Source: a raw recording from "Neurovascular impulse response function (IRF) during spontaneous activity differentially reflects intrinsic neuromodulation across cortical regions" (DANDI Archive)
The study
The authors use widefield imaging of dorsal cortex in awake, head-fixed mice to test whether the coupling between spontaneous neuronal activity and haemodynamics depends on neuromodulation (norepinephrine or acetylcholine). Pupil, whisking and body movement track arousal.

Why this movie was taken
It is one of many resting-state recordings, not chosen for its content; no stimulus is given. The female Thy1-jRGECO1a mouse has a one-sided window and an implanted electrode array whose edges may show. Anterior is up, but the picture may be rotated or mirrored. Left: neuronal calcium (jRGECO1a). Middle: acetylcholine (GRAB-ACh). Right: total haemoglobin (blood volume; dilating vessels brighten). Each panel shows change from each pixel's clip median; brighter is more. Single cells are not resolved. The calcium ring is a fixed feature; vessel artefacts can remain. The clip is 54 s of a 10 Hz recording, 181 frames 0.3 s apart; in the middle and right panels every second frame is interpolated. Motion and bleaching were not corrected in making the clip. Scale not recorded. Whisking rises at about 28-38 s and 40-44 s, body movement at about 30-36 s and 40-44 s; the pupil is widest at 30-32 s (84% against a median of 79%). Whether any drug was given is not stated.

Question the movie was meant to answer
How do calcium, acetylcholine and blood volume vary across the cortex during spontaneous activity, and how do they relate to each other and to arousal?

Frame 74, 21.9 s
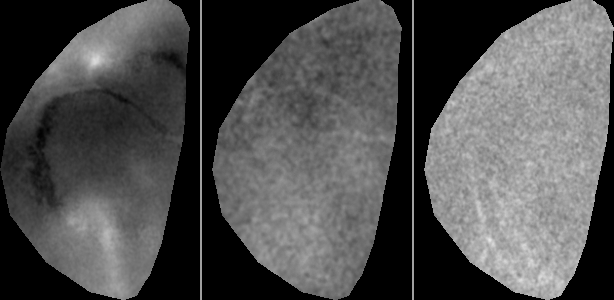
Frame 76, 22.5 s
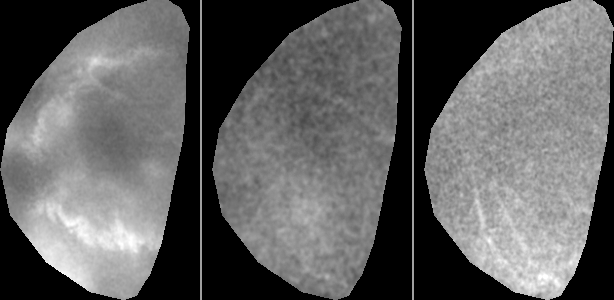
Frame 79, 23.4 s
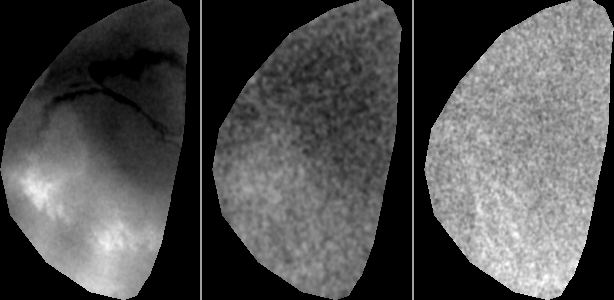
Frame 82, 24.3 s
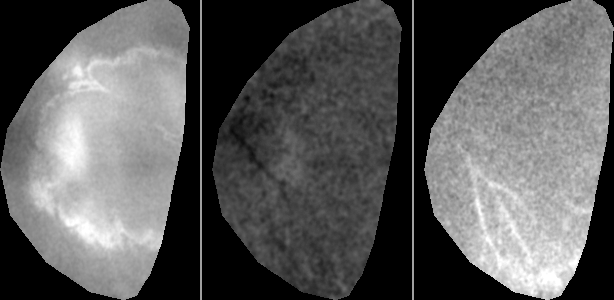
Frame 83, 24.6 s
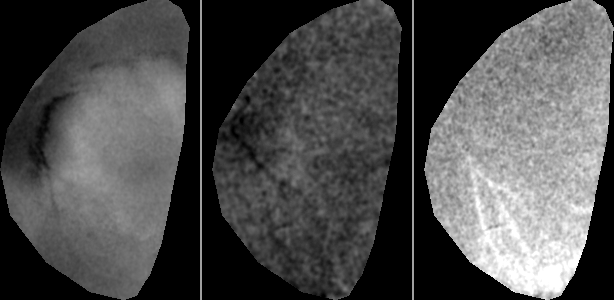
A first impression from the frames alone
Vessel brightening seems to spread from the posterior branches back to the lateral trunk, as conducted upstream dilation would. Seen: after the 21.3 s posterior burst, a thin posterior branch brightens first (21.9 s) and two branches stand out at 22.5-23.1 s. Only by 24.3-24.6 s does the bright line clearly extend laterally and anteriorly to where the branches join. Established: pial arteries here commonly arise laterally, and dilation can be conducted upstream along endothelium. Inference: the order fits retrograde dilation recruiting the feeding artery about 2 s after the burst. Lateral calcium was also active at 23.1-24.3 s, so the trunk may have responded to its own territory.

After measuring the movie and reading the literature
Artery trunk brightens late, cause not settled
In one of the two clear blood-filling episodes of one mouse recording, small vessel branches filled 1.2-1.8 s before the trunk they join, but activity near the trunk also came later, so a signal travelling up the vessel wall is not shown.

Limits first. Deciding between conducted dilation and local response needs repeated posterior bursts without lateral activity, plus flow direction and vessel diameter. None was available. The late trunk is seen in 1 of 2 clear events, in 1 movie of 1 mouse.

What is seen. After the 21.0-21.3 s posterior burst, branches brighten at 22.2 s while the lateral trunk they join shows almost nothing until 23.4-24.0 s. I used only measured frames, 0.6 s apart, since alternate haemoglobin frames are interpolated. Branches had reached 70% of their later contrast when the trunk had reached about 15%, with intervals that overlap slightly. Cross-profiles are near-symmetric ridges, arguing against motion.

What speaks against a general upstream sequence. In the other event, at 0.6-3.6 s, trunk and branches brightened together (0.38 and 0.35 uM at 1.2 s). There calcium beside the trunk had risen first; in the later event it rose about a second after the posterior burst. Lateral tissue off the tree was as late as the trunk (early/late 0.53 and 0.47, against 0.68 on branches). The simplest reading is two territories answering in turn, which I put at about 55%. This is inferred.

What speaks against that reading. Away from the tree, local calcium timing only weakly predicts haemoglobin timing (46 blocks, rho 0.28, p 0.06). Local calcium predicts an earlier trunk than seen, and over the whole clip it explains only 0.14-0.15 of the trunk signal, less than the branch signal does. Tissue off the tree may still be fed by it. In the first event the most lateral trunk also peaked somewhat late. Posterior calcium is clipped.

What speaks against conduction as shown. Adding a delayed branch signal improves the trunk fit from 0.66 to 0.83, but 19 of 79 circular shifts do as well. Conduction remains possible, about 25%; a trunk rise hidden in noise, about 15%.

Repetition was not testable: the same animal's second recording shows the tree too weakly, and four recordings of other mice gave no usable branch order.

The source paper was not found; its record does not mention vessel propagation. The nearest opened paper, PMC7481125, already reports retrograde total-haemoglobin spread in awake mouse pial arteries after stimulation, at about 1.6 mm/s, and PMC12337775 a gap-junction mechanism. What is left as new is at most one spontaneous example with an untested cause.

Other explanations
1. Conducted upstream dilation as main cause of the lag, about 25%, untested. For: branch-to-trunk order; contrast falls from A2 to A1 to trunk at 22.2-22.8 s; the most lateral segments also peaked late in event 1; published HbT speeds of 1.6-2.4 mm/s would give about 1 s over 1.5-2 mm, if that is the path (scale not recorded; inference). Adding branch signal with the best lag raises trunk R2 from 0.66 to 0.83 in 19-28.5 s, but 19 of 79 circular shifts do as well or better, so this term is not significant. Against: trunk onset was not late in event 1.
2. Weak simultaneous trunk rise below detection, about 15%: trunk contrast is only about 0.3 uM even late, and the ratio intervals overlap slightly.
3. Venous filling or motion, about 5%: brightening within about 0.9 s of the burst is fast for a vein (inference), and profiles are ridges. Vessel type and flow direction remain unknown.

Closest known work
PMC7481125 (opened, passages), the nearest: awake mice, sensory stimulus; total Hb increase spread retrogradely from arteriole to upstream pial artery at about 1.6 mm/s, diameter at 1.15 mm/s. Same signal and direction. Differs: stimulus-evoked, four mice, diameters measured. Left as new here: at most that one spontaneous burst shows a similar order, with the mechanism untested.
PMC12337775 (opened, passages): endothelial Cx37/Cx40 set speed (about 4 mm/s) and extent (over 1 mm) of arterial dilation in awake mice; supplies a mechanism, using focal visual or optogenetic stimuli.
PMC10592480 (opened, keyword passages): spontaneous pan-cortical calcium and haemodynamics; the passages found concern vessel-artefact correction.
PMC7935492, PMC6286957, PMC8270975 (not opened; search abstracts): retrograde signals, gap junctions, timing along vascular arbors.

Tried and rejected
First traced paths sat about 2 px off and were redone. Local calcium that included the fixed ring fitted the trunk at R2 0.59 over 1-30 s; with the ring masked, whole-clip R2 fell to 0.14-0.15. An earlier apparent gain from a 1.2 s-delayed branch term (0.61 to 0.82) did not survive a circular-shift test (19 of 79). A block-wise test that local calcium sets Hb timing was only weakly supported off the tree. Cross-correlation outside both events peaks at zero lag, so the lag is not fixed. Diameter could not be measured. Lag maps of other mice were uninformative.
Processing: interpolation cannot create the order, since only measured frames were used. Median subtraction shifts levels, not order. Smoothing (0.8-1.5 px) cannot create a 1 s lag. The 54 s excerpt limits the count to two events and cuts the start of the first. The maps are two-dimensional and mix vessel with underlying tissue; flanks were subtracted. 0.6 s sampling blurs any conduction faster than about 2 mm/s over this distance.

